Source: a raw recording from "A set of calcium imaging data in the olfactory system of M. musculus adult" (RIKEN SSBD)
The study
The authors use in vivo two-photon GCaMP imaging in adult mice to compare activity during nasal airflow and during odors, in sensory neuron cell bodies, their axon terminals in olfactory bulb glomeruli, and mitral/tufted cells.

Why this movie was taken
It is one of several repeat trials at different airflow rates: field posterior1, rate 200 (probably mL/min), trial 4. It films olfactory sensory neuron axon terminals in glomeruli; the GCaMP variant and mouse line are not given. Both panels show the same 509 x 509 µm field (1.99 µm per pixel). Left: fluorescence in gray, fixed contrast, gamma 0.8, lightly smoothed. Right: dF/F against the mean of 0-9 s, 4 µm blur (black no change; red +12%, yellow +32%, white +60% or more; blue -10%, cyan -20%). 104 frames, 0.429 s apart, 0.0 to 44.2 s of a 45 s recording, 3-frame running mean. Stimulus times are not recorded; onset near 13 s is inferred from sampled trials of the series, and the end is unknown. No motion or bleaching correction; detector offset not subtracted. Sniffs cannot be resolved; fast flicker or banding may be aliasing.

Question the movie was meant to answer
Does calcium in these axon terminals change in relation to nasal airflow at this rate, and if so where and when?

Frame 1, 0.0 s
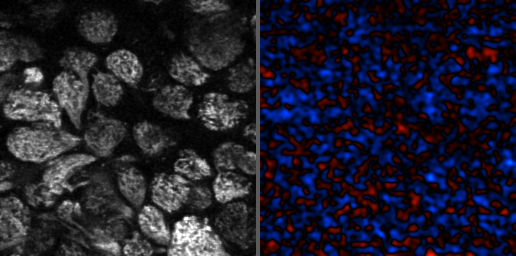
Olfactory sensory neurons in the nose send their axons to the surface of the olfactory bulb, where axons sharing one odorant receptor converge on the same glomerulus and release glutamate onto mitral, tufted and periglomerular cells. Each grainy, GCaMP-filled ball here, roughly 50 to 100 µm across, is one such knot of terminals. Some taper into tails or streaks, probably axon bundles entering from the nerve layer, and the dark gaps between them probably hold unlabelled periglomerular cells and vessels.

When spikes arrive, calcium enters the terminals and GCaMP brightens, so the signal reports summed presynaptic input, scaled by local inhibition of release. In other work, many sensory neurons respond to mechanical force as well as odor, so airflow alone might drive certain glomeruli. This trial asks which ones.

For now the terminals are at baseline. The dF/F map is a fine mottle of small rises and dips that crosses glomeruli and gaps alike, and in the close-up no patch fills a glomerular outline, so no glomerulus stands out as active. The differences in resting brightness between glomeruli probably reflect indicator level, axon density, depth and resting calcium together, so a bright glomerulus is not necessarily an active one.

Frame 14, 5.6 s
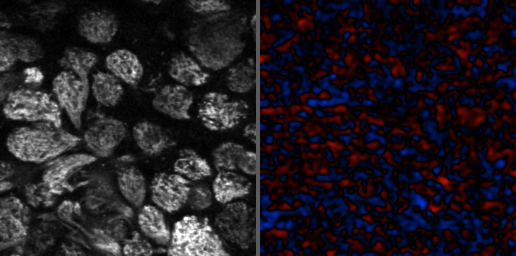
The sensory terminals stay at rest: over these 5.6 s no glomerulus rises and holds, and the resting pattern of bright and dim glomeruli is unchanged. This stretch is also part of the reference period, so it mainly shows how much the signal wanders before the inferred airflow onset.

That wander is not purely random grain. Weak rises and dips sometimes line up as bands across the field, as around 0.9 s, and are gone or elsewhere within a second or so. They run through several glomeruli and the gaps between them alike, so they do not look like receptor-specific input, which should fill single glomeruli. In other work, breathing alone can drive sensory terminals rhythmically; a scan slower than the sniffs could turn such a shared rhythm into bands. Slight brain movement with breath or pulse, or laser fluctuation, would look similar, and this movie cannot separate them. A convincing airflow response must therefore follow glomerular outlines and outlast these bands.

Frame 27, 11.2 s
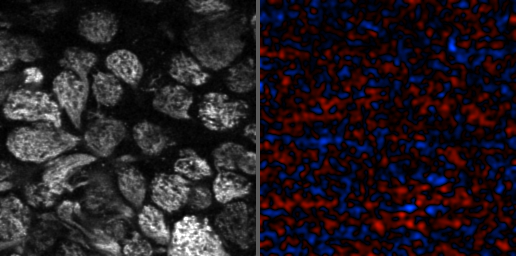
The sensory terminals are still at baseline just before the inferred airflow onset: no glomerulus rises as a unit and holds, and the resting pattern is unchanged. From about 9 s the signal is outside the reference period, so it could have drifted away from its mean, yet rises and dips remain roughly mixed.

The shared wander does swing here. Weak dips are widespread around 8.6 s and weak rises more common by 10.3 s, strongest as a streak over the cluster of glomeruli toward the lower right. By 11.2 s that streak has broken into a mix of rises and dips. A change that reverses within a second or two and ignores glomerular borders is not convincing evoked input. Breathing-locked calcium in many terminals, sampled too slowly, could probably produce it, but so could slight tissue movement or laser fluctuation. Either way, an airflow response must exceed this swing and persist.

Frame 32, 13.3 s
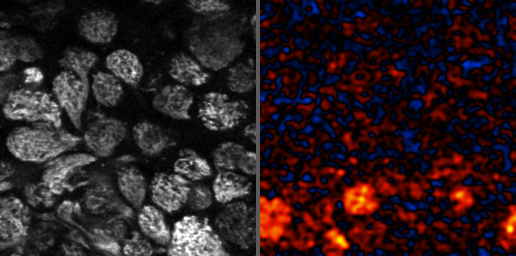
Sensory axons entering a few glomeruli have begun to fire, and calcium is rising in their terminals. Nothing persisted beyond the shared bands through 12.9 s, but by 13.3 s a sliver of a glomerulus at the right edge, a dim glomerulus among the axon bundles and one at the lower-left edge are filled by rises averaging roughly 15 to 20%. The small, dim glomerulus between two bright neighbours and a patch near the lower bundles rise almost as much.

These rises follow glomerular borders and exceed the earlier wander, as receptor-specific input should. The very bright glomerulus nearby barely changes, so resting brightness does not predict the response. The timing fits the inferred airflow onset; force-sensitive sensory neurons could be the source, though trace odor in the air could do the same.

Strong rises are confined to the lower part of the field. If the onset fell mid-scan, upper glomeruli may not have been sampled yet, so this is not yet a map of responders. Frame averaging also blurs the onset and probably understates its size.

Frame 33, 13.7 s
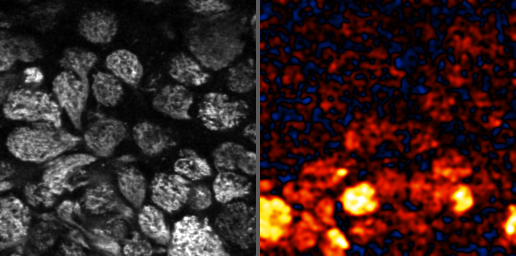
Calcium keeps building in the terminals that responded first, so their sensory axons are probably still firing. The dim glomerulus among the axon bundles and the one at the lower-left edge more than double their rise, to averages of about 45% and 33%, within the same outlines. The right-edge patch and the small, dim glomerulus between bright neighbours reach about the same, and the lower-bundle patch also strengthens. The frame averaging could itself turn a step into this ramp, so the true speed is unknown.

Weaker rises now reach more of the lower field, including the streaked axon bundle or glomerulus, where one thin strip stands out, and the central glomeruli at about 5%. This gradation probably reflects differing receptor sensitivity or delay.

The very bright glomerulus still barely changes. Upper glomeruli have probably now been sampled after onset, yet none rises comparably, so they respond later, weakly or not at all.

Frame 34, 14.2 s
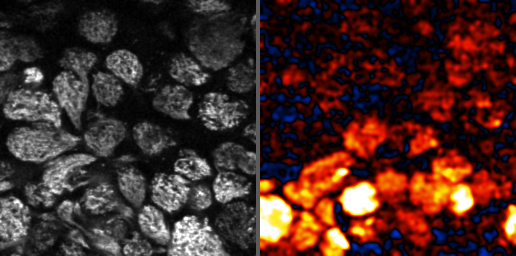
Sensory input is spreading to more glomeruli while calcium keeps climbing in the first responders. The dim glomerulus among the axon bundles and the one at the lower-left edge now reach the top of the map's scale, about 60%, over much of their area, so the map would hide any further rise there.

The two central glomeruli now fill much of their outlines, averaging 10 to 13%, as do the streaked one and several lower neighbours, more strongly. They probably belong to less sensitive receptors or to axons recruited slightly later. Dark gaps between them argue against a field-wide brightness change.

Smaller but clear rises, roughly 6 to 10%, now fill the large dim upper-right glomerulus and the two right-hand ones below it, and the bright oval glomerulus just left of the very bright one; each is several times its own baseline wander. The airflow therefore recruits far more receptor types than the strongest few, each to its own degree. The very bright glomerulus and the large left pair still barely change, so the input is selective. A single step would look fully risen about now, so continued growth would mean truly slow build-up.

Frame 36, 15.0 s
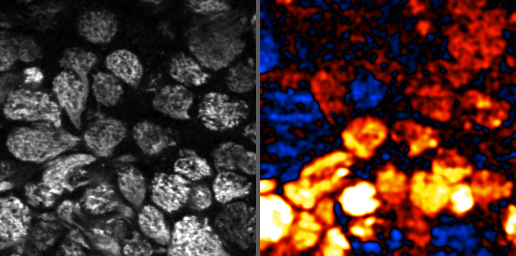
Sensory input now pushes glomeruli in opposite directions: calcium is high in responders while falling below baseline in several others. The strongest responders had essentially finished rising within about a second, close to a step once frame averaging is allowed for, so their axons probably switched on together. The glomerulus by the lower-left bundles and a small bright patch at the left edge still climb, so their build-up is truly slow, from later recruitment or slower calcium handling. The large, dim upper-right glomerulus now holds a weak rise across its outline, while the brief rise in the oval glomerulus beside the very bright one has stopped growing.

Dips of roughly 2 to 6% have appeared since about 14.6 s in the glomerulus at the upper-left edge, the small one beside the tapered one, the large left pair and the very bright one. The tapered glomerulus rises weakly at the same level as its dimming neighbour, so a shared scan-line fluctuation is unlikely. These terminals could be losing their own spontaneous or breathing-driven firing, which isolated sensory neurons do show in other work [PMC13116878]. GABA and dopamine from local interneurons can also inhibit terminals [PMC7304284], but the GABA-B effect is reported to act mostly within the active glomerulus [PMC7335155], and these dip without a clear prior rise.

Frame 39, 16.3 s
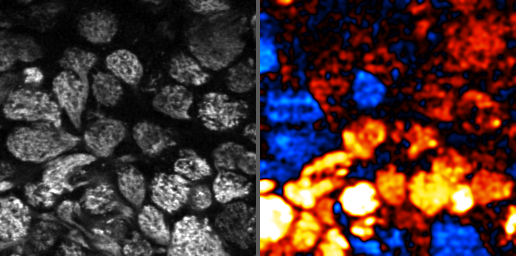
Calcium keeps falling in the suppressed terminals while the excited ones level off, so the two groups are now on different time courses. The dips deepen steadily from 15.0 to 16.3 s, to about 7 to 11%, in the glomerulus at the upper-left edge, the small one beside the tapered one, both large left glomeruli and the very bright one. They fill outlines, persist and grow, so they now differ from the earlier bands.

Such a gradual fall is what calcium clearance and slow GCaMP decay would give if axons had lost spontaneous or breathing-driven firing; presynaptic inhibition building through local interneurons could look the same. Slow focal drift is not excluded, although glomerular shapes look unchanged.

The streaked and upper central glomeruli roughly hold, as does the large upper-right one, while the tapered glomerulus weakens slightly. The map is at its ceiling for the strongest responders, but raw fluorescence shows two of them, the dim glomerulus among the axon bundles and the small dim one, already slipping by about 5 to 10%, while the small left-edge patch still rises. Their input has peaked, and adaptation may be starting in the strongest.

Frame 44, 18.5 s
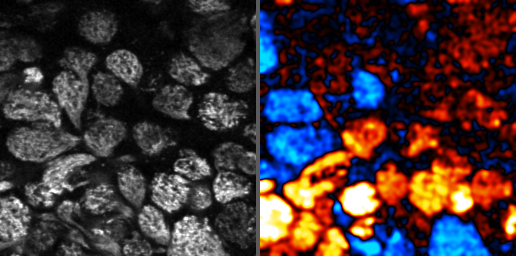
Calcium now drifts downward in both groups of terminals: the suppressed glomeruli sink further while most responders lose part of their rise. The dips deepen gradually to about 12 to 16% in the small glomerulus beside the tapered one, the left pair, the upper-left edge and the very bright one. Their slowing source of calcium has therefore not recovered, whether the cause is lost baseline firing or sustained presynaptic inhibition.

The large upper-right glomerulus fades, the tapered one and the oval one beside the very bright glomerulus return nearly to baseline, and several lower responders weaken modestly. Although the map still shows the strongest near its ceiling, raw fluorescence shows the dim glomerulus among the axon bundles about 15% below its peak and the small dim one about 25% below. Sensory neuron adaptation or growing presynaptic inhibition could do this while the stimulus continues; falling airflow is possible too, but the small left-edge patch and the glomerulus by the lower-left bundles have not declined, so the input has not simply tapered for all.

Those exceptions, and the bright round upper glomerulus staying near baseline, also rule out uniform dimming by bleaching. A small focal shift could still add to individual changes. Patchy hot spots in the grainy right-hand glomerulus could be axon subsets or slight movement.

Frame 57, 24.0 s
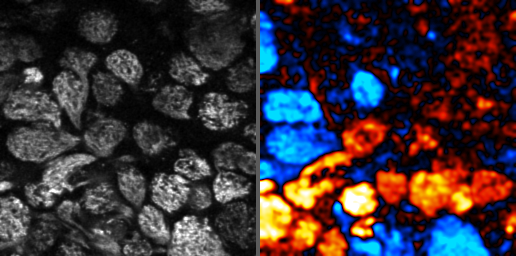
Calcium in the strongest responders has been sagging since soon after onset and now falls abruptly, so their sensory input is probably being withdrawn. By 23.2 s the dim glomerulus among the axon bundles had lost nearly 30% of its peak rise and the small, dim one about a third, although the map still showed much of both near its ceiling; this slow sag looks like adaptation or growing presynaptic inhibition during sustained drive. Between 23.2 and 24.0 s the right-edge patch loses about half of what remained, the small dim one about a third, the lower-left-edge one somewhat less and the dim glomerulus among the bundles least. The upper central and lower-bundle responders also drop. A nearly simultaneous fall would fit airflow beginning to end, but so short a step could also be fluctuation.

The suppressed terminals had sunk to about 14 to 18% below baseline, parts of them at the map's lower limit, and most still do not recover; the one at the upper-left edge may be starting to. Slower recovery, continuing inhibition or focal drift could explain this lag.

The grainy right-hand glomerulus keeps one persistent hot spot as the rest fades, which suggests a few active axons or slight tissue movement rather than whole-glomerulus input.

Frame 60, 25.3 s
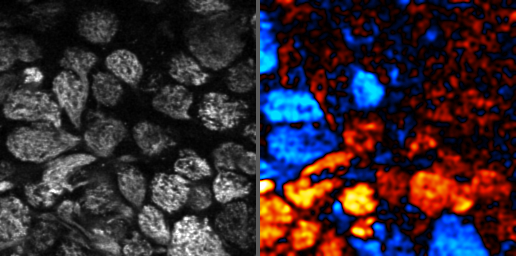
Sensory input is now withdrawing across the responders, so the drop at 24.0 s was the start of a real decline. Calcium falls steadily in each frame: the dim glomerulus among the axon bundles and the lower-left-edge one leave the map's ceiling for averages of roughly 30% and 20%, the large lower-right responder and its neighbours weaken together, and the upper central one fades. The small left-edge patch barely falls. The gradual decline fits calcium clearance and slow GCaMP decay after firing drops, though airflow tapering off could look the same.

The suppressed terminals have begun to move the other way. The glomerulus at the upper-left edge, the very bright one and the lower of the left pair shallow most clearly, by about 3 to 5%, and the small one beside the tapered glomerulus slightly; the upper of the left pair barely changes. Both groups heading toward baseline together argues against bleaching as the main cause of the dips, and suggests airflow ended near 23 to 24 s, releasing either presynaptic inhibition or suppressed baseline firing.

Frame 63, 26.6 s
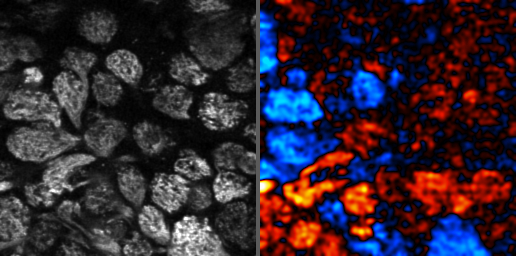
Sensory terminals continue to clear calcium, so their axons have probably stopped firing or are firing much less. The dim glomerulus among the axon bundles falls from roughly 30% to 17%, mostly by 26.2 s. This slowing fits clearance and GCaMP decay after input drops, though frame averaging blurs its shape. The large glomerulus at the lower-left edge falls faster, to under 10%, while the large lower-right responder and its neighbours lose less. The small bright patch at the left edge stays highest by far, still above 45%, perhaps from lingering firing or slower clearance.

Recovery of the suppressed terminals is uneven: the small glomerulus beside the tapered one shallows from about 17% to 12% below baseline, while the left pair and very bright glomerulus change by only 1 to 2%. A new dip of about 10% also fills the small bright upper-left glomerulus, which stayed near baseline through the stimulus, and a dip spreads in the axon bundle beside the dim responder. These could be late inhibition, but slow focal drift or bleaching could also lower the baseline, so the argument against bleaching holds only for some glomeruli.

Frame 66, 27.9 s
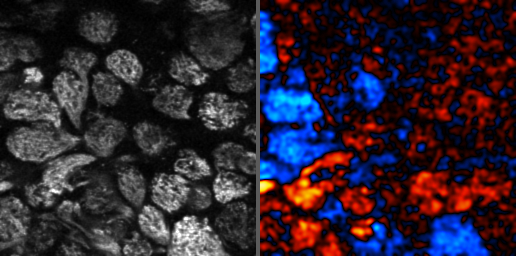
The responding terminals are still clearing calcium, but more slowly and at clearly different rates. The dim glomerulus among the axon bundles slips from about 17% to 7%, and the large lower-left-edge glomerulus, once near the map's ceiling, is now a patchy rise of about 3%, close to the earlier wander. The upper central glomerulus also thins out.

By contrast, the streaked glomerulus, which rose only moderately, still holds about 13 to 18% along its two strips, and the small left-edge patch remains well above 30% although it has lost about a quarter. If indicator decay alone set the pace, strong and moderate responders should shrink in similar proportion. The mismatch suggests lingering firing in some axons, or glomerulus-specific calcium clearance, though local focal drift could also hold a signal up.

The suppressed terminals recover little. The small glomerulus beside the tapered one shallows slightly, while the left pair stays about 10 to 15% down. For that pair, prolonged inhibition, slow return of baseline firing, or drift now looks more likely than prompt release when airflow ends.

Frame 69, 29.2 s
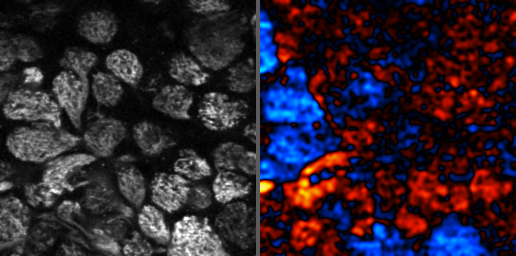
Most sensory terminals keep drifting back toward baseline, but one glomerulus now gains calcium. The bright oval glomerulus just left of the very bright one, which had responded briefly at onset, is near baseline at 27.9 s, brightens by 28.8 s and fills much of its outline at roughly 7 to 10% by 29.2 s, while its very bright neighbour stays about 10% down. This selective rise comes well after the inferred airflow end, so it could be rebound, an off-response or spontaneous firing. The three repeat trials at this rate show no comparable rise at this moment, which favours spontaneous activity over an off-response tied to airflow. Frame averaging could spread a step into this ramp.

The dim glomerulus among the axon bundles is nearly cleared, while the streaked glomerulus still holds about 15% along its strips and the left-edge patch does not fall.

The small glomerulus beside the tapered one has broken into patchy, shallow dips, and the left pair now shallows slightly, so these dips are partly reversible. Yet a thin rise along the tapered glomerulus's edge and a split rise and dip at the upper-left edge suggest slight tissue movement also contributes.

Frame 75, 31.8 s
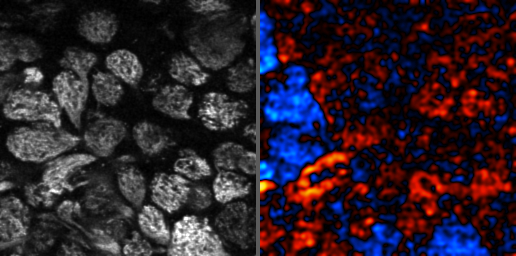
The late-rising glomerulus beside the very bright one is losing its calcium again. It holds about 9% to 30.0 s, then thins to a few weak patches by 31.8 s, so that event was transient. A brief burst could explain it; sustained new input could not.

Other terminals settle at their own pace. The small, dim glomerulus between bright neighbours, an early strong responder, still matches those neighbours at 30.5 s but sinks almost to baseline by 31.8 s, while they stay near 7%. The left-edge patch, much the slowest, still holds about a quarter to a third above baseline even as it falls, and the streaked glomerulus keeps about 15% along its strips. This again points to lingering firing or glomerulus-specific clearance rather than one common decay.

The small glomerulus beside the tapered one is now only faintly below baseline, whereas the left pair has recovered to about 5 to 10% down and the upper-left edge stays near 10% down, so release from suppression is also uneven.

The grainy right-hand glomerulus and its neighbour show weak rises that match their outlines more clearly by 31.3 s, possibly baseline firing or slight movement, since weak wander continues across the upper field.

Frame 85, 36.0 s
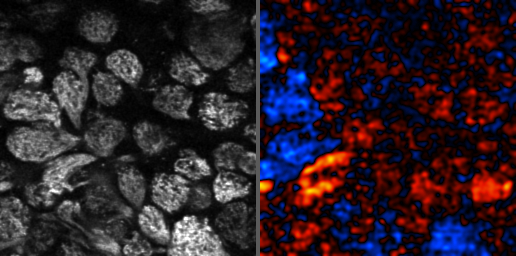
Most evoked input is gone, but some terminals hold an offset instead of decaying to baseline. The dim glomerulus among the axon bundles, once near the map's ceiling, is now a mix of weak rises and dips around baseline, so its calcium has essentially cleared.

The streaked glomerulus, by contrast, gains slightly, to about 18% along two strips and 25% in the hottest spots. Slow clearance alone should have shown decline over these 4 s, so that earlier explanation weakens; continued firing or a small focal shift in these streaked axons is more likely. The bright right-hand neighbour of the small, dim glomerulus also becomes slightly fuller, at about 12% by 36.0 s, while the left-hand neighbour strengthens weakly around 32.6 to 33.0 s and then fades, so their late activity is not shared. The small left-edge patch meanwhile keeps some calcium, at about 24%.

The left pair and very bright glomerulus remain only about 5 to 8% down, and the upper-left edge has crept up to a similar level. Such residual offsets in both directions could come from lasting changes in spontaneous input or inhibition that return slowly, or from slow tissue drift.

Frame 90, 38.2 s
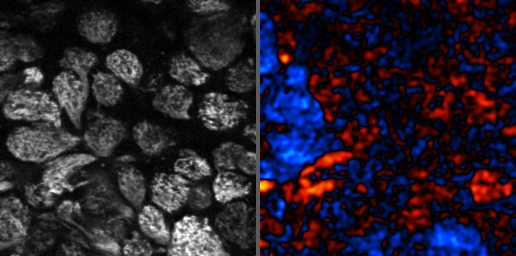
The terminals that had held a late rise are now slowly losing calcium, so their raised level was not a stable new baseline. The streaked glomerulus dims gradually from about 18% to 12% along its two strips, and the bright right-hand neighbour of the small, dim glomerulus falls by half, from a full rise of about 12% into a patchy one. This weakens the 36.0 s argument against slow clearance in the streaked axons; waning residual firing would fit equally well. Part of the loss is shared, since average brightness over the glomeruli also slips by about 2%.

The left pair does not follow clearly: both glomeruli stay about 7% down and fill their outlines more evenly, with the lower one sinking only within the wander, and the very bright one barely changes. Their suppression is therefore neither deepening nor lifting in this interval. The small shared downward shift could be bleaching, slow focal drift or a change in breathing-driven input. The fixed hot spot beside the upper-left dips also hints at displaced tissue.

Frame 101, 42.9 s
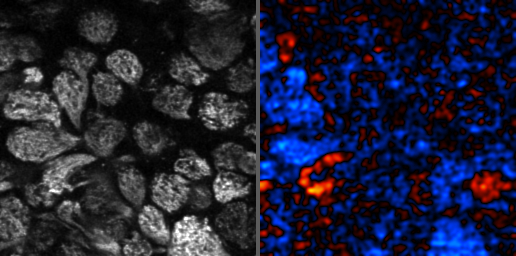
Two groups of sensory terminals keep a raised calcium signal to near the end of the trial. The bright right-hand neighbour of the small, dim glomerulus stays filled at about 7%, with parts near 10 to 15%. The streaked glomerulus regains calcium by 41.6 s, its lower strip reaching about 16% and its hottest spot nearly 30%; by 42.9 s the lower strip holds while the upper one fades. The loss at 38.2 s was therefore not a steady decline. The left pair shallows a little by 41.6 s and is back to 7 or 8% down by 42.9 s, so it only wanders.

The left-hand bright neighbour and the oval glomerulus beside the very bright one gain weak rises around 39.9 to 40.3 s, then largely lose them by 42.1 s. Brief spontaneous or breathing-driven firing could do this, though they barely exceed the wander.

By 42.9 s weak dips spread over many glomeruli and the gaps between them, lowering the average by about 3%, so this is probably a shared brightness shift, not receptor-specific suppression. The right-hand and streaked rises stand out despite it, favouring residual firing or local tissue displacement over general drift.

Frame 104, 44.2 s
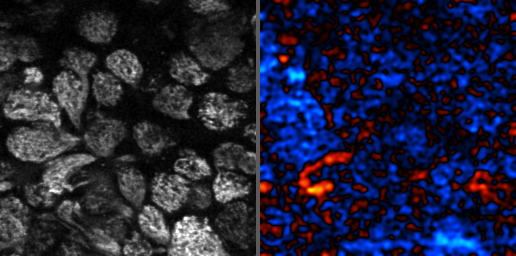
The sensory terminals end the trial with the evoked input mostly gone and a few offsets left. The bright right-hand neighbour of the small, dim glomerulus loses its full rise and is patchy by 43.8 to 44.2 s, so its late rise is fading into the wander, perhaps as brief residual firing ends.

The streaked glomerulus holds two narrow strips at roughly 8 to 15%, up to 25% in the hottest spots, mostly along its margins. The tissue has shifted sideways by only about 0.3 µm since the start, too little to account for most of that signal, although a change of focus or residual firing could. The left pair stays about 6 to 8% down, and the small bright upper-left glomerulus deepens to about 16%, far too late to be a direct airflow effect. A shared dimming of about 3% across the field contributes to both; altered spontaneous input could add to it.

Overall, selected terminals probably gained calcium with airflow from about 13 s and lost it from about 24 s, while others fell. Without stimulus times or an odor-free control, mechanical sensing remains unproven.

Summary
Olfactory sensory axons sharing one receptor converge on a glomerulus. Spikes bring calcium into their terminals, which GCaMP reports as summed presynaptic input. Until about 13 s the terminals stayed at rest, apart from a weak wander crossing glomerular borders. By 13.3 s calcium was rising in a few glomeruli in the lower field. The dim one among the axon bundles, the one at the lower-left edge and the small dim one approached or reached the map's 60% ceiling by 14.2 s, close to a step, while many others rose moderately or weakly, some only briefly. From about 14.6 to 15.0 s other terminals lost calcium, including the upper-left edge, the left pair, the very bright glomerulus and the small one beside the tapered glomerulus, reaching roughly 15 to 20% below baseline by 21 to 24 s. The strongest responders meanwhile sagged by about a third from their peak, then fell quickly from about 23.6 s, probably because firing dropped, and most were near baseline by 32 s. Suppression reversed unevenly: the small glomerulus recovered, while the left pair and very bright one recovered only about half. The streaked glomerulus kept narrow raised strips to the end.

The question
Yes for timing and place, with the cause open. Calcium clearly changes in selected terminals: it rises from 13.3 s, is strong by 14.2 s and falls from about 23.6 to 24.0 s, while another set dips from about 14.6 to 15.0 s. Both signs follow glomerular outlines with mostly dark gaps, so a field-wide artifact is unlikely. Three repeat trials at this rate show the same onset, the same decline near 24 s and the same rising and dipping glomeruli, so the pattern belongs to a timed event, though stimulus times remain inferred. One trial at rate 300 drove several moderate responders harder, and one at rate 50 gave rises that ended within a few seconds, so rate probably matters. None of this separates force from trace odor or changed sniffing. In other work, airflow drove sensory axons in about half of glomeruli [PMC13116878]. Small offsets late in the trial may be drift.

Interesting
1. Suppression appeared by 15.0 s, about a second after the first rises, deepened for seconds, and recurred in the same glomeruli in every repeat. It could be loss of spontaneous or breathing-driven firing, inhibition at the receptor, or presynaptic inhibition driven by active glomeruli. I am confident the dips are real and unsure of the cause; GABA-B inhibition is reported to stay largely within a glomerulus [PMC7335155], which makes lateral inhibition less likely. Blocking GABA-B and D2 receptors, with calcium imaging of the same axons' cell bodies, would separate these.

2. Two of the strongest responders were dim at rest, while the very bright glomerulus was suppressed. Low resting calcium could leave more room for a rise, although bright neighbours also rose. My confidence is low, since expression, depth and detector offset affect dF/F. Co-expressing a calcium-insensitive red protein and silencing spontaneous firing would test it.

3. Glomeruli cleared calcium at very different rates. By about 29 s the dim glomerulus among the bundles kept under 10% of its late-stimulus rise, but the small left-edge patch, which also rose slowly, kept about 60%; the repeats showed 50 to 70% for that patch. Receptor-specific lingering firing or different clearance could explain this. I am moderately confident, as the patch lies at the image edge, where slight movement matters. Motion correction and recorded airflow, plus brief nerve stimulation to measure clearance, would decide.

